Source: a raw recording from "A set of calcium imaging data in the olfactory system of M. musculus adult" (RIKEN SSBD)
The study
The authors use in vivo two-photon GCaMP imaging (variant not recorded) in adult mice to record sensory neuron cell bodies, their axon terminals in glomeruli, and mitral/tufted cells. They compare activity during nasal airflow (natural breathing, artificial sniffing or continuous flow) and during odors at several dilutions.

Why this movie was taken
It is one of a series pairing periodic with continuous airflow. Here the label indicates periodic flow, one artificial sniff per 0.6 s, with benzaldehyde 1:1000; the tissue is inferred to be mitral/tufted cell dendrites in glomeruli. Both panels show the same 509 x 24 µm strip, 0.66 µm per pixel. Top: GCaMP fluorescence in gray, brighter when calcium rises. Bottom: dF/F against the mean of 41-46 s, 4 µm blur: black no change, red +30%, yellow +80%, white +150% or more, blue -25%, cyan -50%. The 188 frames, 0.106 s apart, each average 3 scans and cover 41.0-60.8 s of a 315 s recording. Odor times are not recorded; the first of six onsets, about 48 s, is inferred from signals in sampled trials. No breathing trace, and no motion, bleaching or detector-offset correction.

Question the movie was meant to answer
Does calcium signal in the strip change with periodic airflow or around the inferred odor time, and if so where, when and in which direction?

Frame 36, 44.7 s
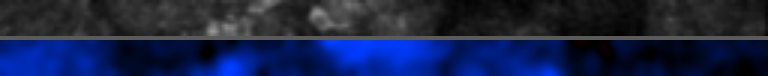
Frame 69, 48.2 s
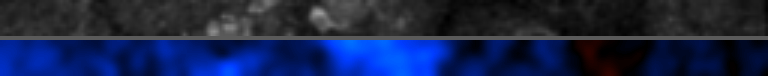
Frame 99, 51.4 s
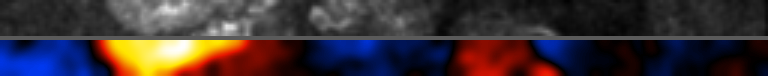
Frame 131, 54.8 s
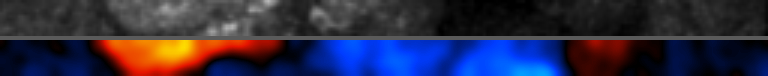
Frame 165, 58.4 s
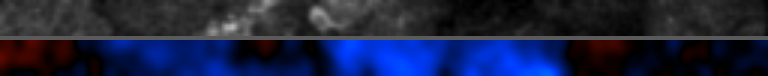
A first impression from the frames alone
The bright cluster opposes the adjacent odor-driven tissue, then becomes enhanced before the airflow domain recovers. Seen: at 48.8, 49.5 and 50.0 s the cluster stays about 20-25% below baseline although the tissue touching it is far above baseline. At those moments it matches the airflow domain, tens of µm away. At 52.2 and 52.9 s it and its surroundings are already about 20-30% above baseline while the airflow domain is still below. At 55.6-56.2 s it remains clearly positive. Inference: the cluster may belong to juxtaglomerular or external tufted cells wired to the airflow glomerulus, or to a separate glomerulus, later facilitated or disinhibited. Fluorescence spreading from the excited neighbour would push its signal the other way early on, so the early opposition is probably real.

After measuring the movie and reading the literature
Bright cluster keeps airflow rhythm through the odor
A small bright cluster beside a strongly odor-excited area of the mouse olfactory bulb kept pulsing with each puff of air through the one odor presentation examined, and its apparent opposition to its neighbour comes largely from looking at frames that fall between puffs.

What cannot be tested comes first: there is no z-stack, sniff trace or source paper, and only one odor presentation per airflow type. Identity, wiring and cause of the cluster are therefore inference.

In this strip of olfactory bulb, a few bright puncta sit at the lower edge of a domain that benzaldehyde excites strongly. The first reader saw the puncta below baseline while their neighbour blazed, then above baseline before a more distant airflow-driven domain recovered, and inferred wiring to that domain with later facilitation.

The quoted values are correct, but they sample a rhythm. Before odor the cluster rises and falls every 0.600 s with the artificial sniff, by about 34% either way. The early frames lie at or next to troughs, and the cluster rises with the strong domain in 2 of 2 bursts. It opposes that domain in 4 of 12 frames there, and in 0 of 11 odor-time cycles does its raw trough pass below the pre-odor minimum. The neighbour looks opposite because its much larger signal does not return to baseline between sniffs. The cited positive frames near 52-53 s are likewise near peaks: one frame later the cluster is about zero, and it is -11% and -25% at 55.4 and 56.0 s. The late mean rise of about 10% falls to roughly zero at surround coefficients of 0.7-0.8, so facilitation is not supported in this trial.

What remains is modest. Peak-to-peak rhythm stays in the pre-odor range in 8 of 11 cycles, and just below in 3. The airflow domain manages 4 of 11 and nearly stops in one cycle, with a mean of -46% at 50.1-51.3 s. That divergence argues against the cluster being simply part of the airflow domain. From about 50.1 s there is genuine antiphase with the strong domain, because the domain's rhythm has moved half a cycle.

Against this reading: far-right tissue and the region between cluster and airflow domain also keep 92% and 80% of their rhythm. Corrected peaks are below range in 2 of 11 cycles and corrected troughs in 3 of 11, so mild early inhibition is possible. The continuous-airflow movie shows a late cluster rise of about 50% that survives surround subtraction and, separately, lateral registration, so the cluster has some odor-related signal there, unless focus changed.

Still-frame excerpting produced the impression of sustained states; averaging three scans blunts peaks but cannot create the rhythm. Motion is at most about 1 um and does not match the pattern.

The nearest opened paper, PMC6597857, already shows a cell with the same inhalation-linked response in clean air and odorant. I rate this a largely ordinary, sampling-distorted observation with a small remainder.

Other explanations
1. Cluster belongs to the airflow glomerulus (first reader). For: r 0.98 before odor. Against: nearly every region follows the sniff before odor (cluster-strong domain r 0.90), so the match is weakly diagnostic; the airflow domain loses mean and rhythm at 50.1-51.3 s (amplitude ratio 0.40-0.54) while the cluster does not (0.95-1.01). Different cells of one glomerulus could still differ. About 20%.
2. True early lateral inhibition of the cluster. For: corrected peaks below the pre-odor range in 2 of 11 cycles and corrected troughs below it in 3 of 11; a raw gap dip to -36 in continuous flow against a baseline minimum of -21.5. Against: raw peaks are not reduced (0 of 11 below range), and corrected values depend on the coefficient. About 25%, in part compatible with the best explanation.
3. Late facilitation or disinhibition. For: a late rise with continuous airflow that survives surround subtraction (+35% at coefficient 1.0) and, separately, lateral registration (18 of 18 frames). Against: in this movie it is +10% raw and about zero after subtraction. Focus change along z is not excluded, and in the continuous movie the fitted y-shift in the first registration correlated with the cluster at -0.73. About 20%.
4. Motion or focus producing the rhythm. Against: small displacement, modulation with the cluster's shape, sniff-rate period. Airflow-locked z-movement cannot be tested, but the 50.1-51.3 s loss of rhythm in some regions and not others argues against global movement. About 5%.
5. Light spreading from the strong domain. It explains the late additive offset; it cannot produce the rhythm, which is in antiphase to the domain after 50.1 s.
6. Sampling or averaging. The choice of stills produced the impression of sustained opposition and sustained later elevation. Averaging 3 scans cannot create the 0.6 s rhythm, but it limits the precision of per-cycle peaks.

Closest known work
Nearest: PMC6597857 (passages opened), two-photon GCaMP6f with artificial inhalation. It reports clean-air responses in 9.5% of superficial tufted cells and an example cell whose inhalation-linked suppression was the same in clean air and odorant. Same: an inhalation-locked signal unchanged by odor. Different: 0.25 Hz inhalation, identified cell classes, and that example is suppressed by inhalation. Left as new: only the cycle-by-cycle contrast, in one presentation, between one cluster that keeps its rhythm, a nearby airflow domain that loses it, and an adjoining odor domain that shifts phase.
PMC3578271 (passages opened): juxtaglomerular neurons have respiration-locked background firing, and odor-activated or inhibited cells lie mostly within 20 um of their own glomerulus; 8.5% of ON cells lay near inhibited glomeruli. Same: differing responses close together, respiration-locked background. Different: no controlled airflow, and no cycle-by-cycle imaging during odor in the passages read.
PMC7378796 (passages opened): sniff-locked mitral and tufted signals without odor; mitral cells advance phase with odor while tufted cells change rate. Same: airflow locking and odor-dependent phase. Different: no cluster-against-domain comparison in the passages read.
PMC3610170 (opened, but search terms gave no match; abstract only).

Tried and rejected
- Early opposition as a sustained state: rejected by full-rate traces; 4 of 12 frames in the burst period.
- Late enhancement in the periodic movie: not robust to surround subtraction at coefficients 0-1, nor clear in a motion-regressed pattern fit (late gain 0.06-0.07 of F0; cycle means 1-13, pre SD 4.9).
- Lateral motion as the cause of the rhythm: rejected. The first motion script failed on a library argument and was rewritten.
- Lateral motion as the cause of the late rise in continuous airflow: not supported after registration on regions excluding the cluster.
- The cluster as the only place that keeps its rhythm: rejected (far right 0.92, between-region 0.80).
- Mask choice: amplitude similar for four thresholds.
- Gray-level clipping: present at peaks, so rechecked in the dF/F panel. There peaks are 29-37 against 24 before, and troughs -11 to -28 against -27: mostly an upward offset, not a change of amplitude.
- dF/F percentages are larger in gray than in the panel, probably because of the display black level and the panel's blur and uncorrected offset (inference).

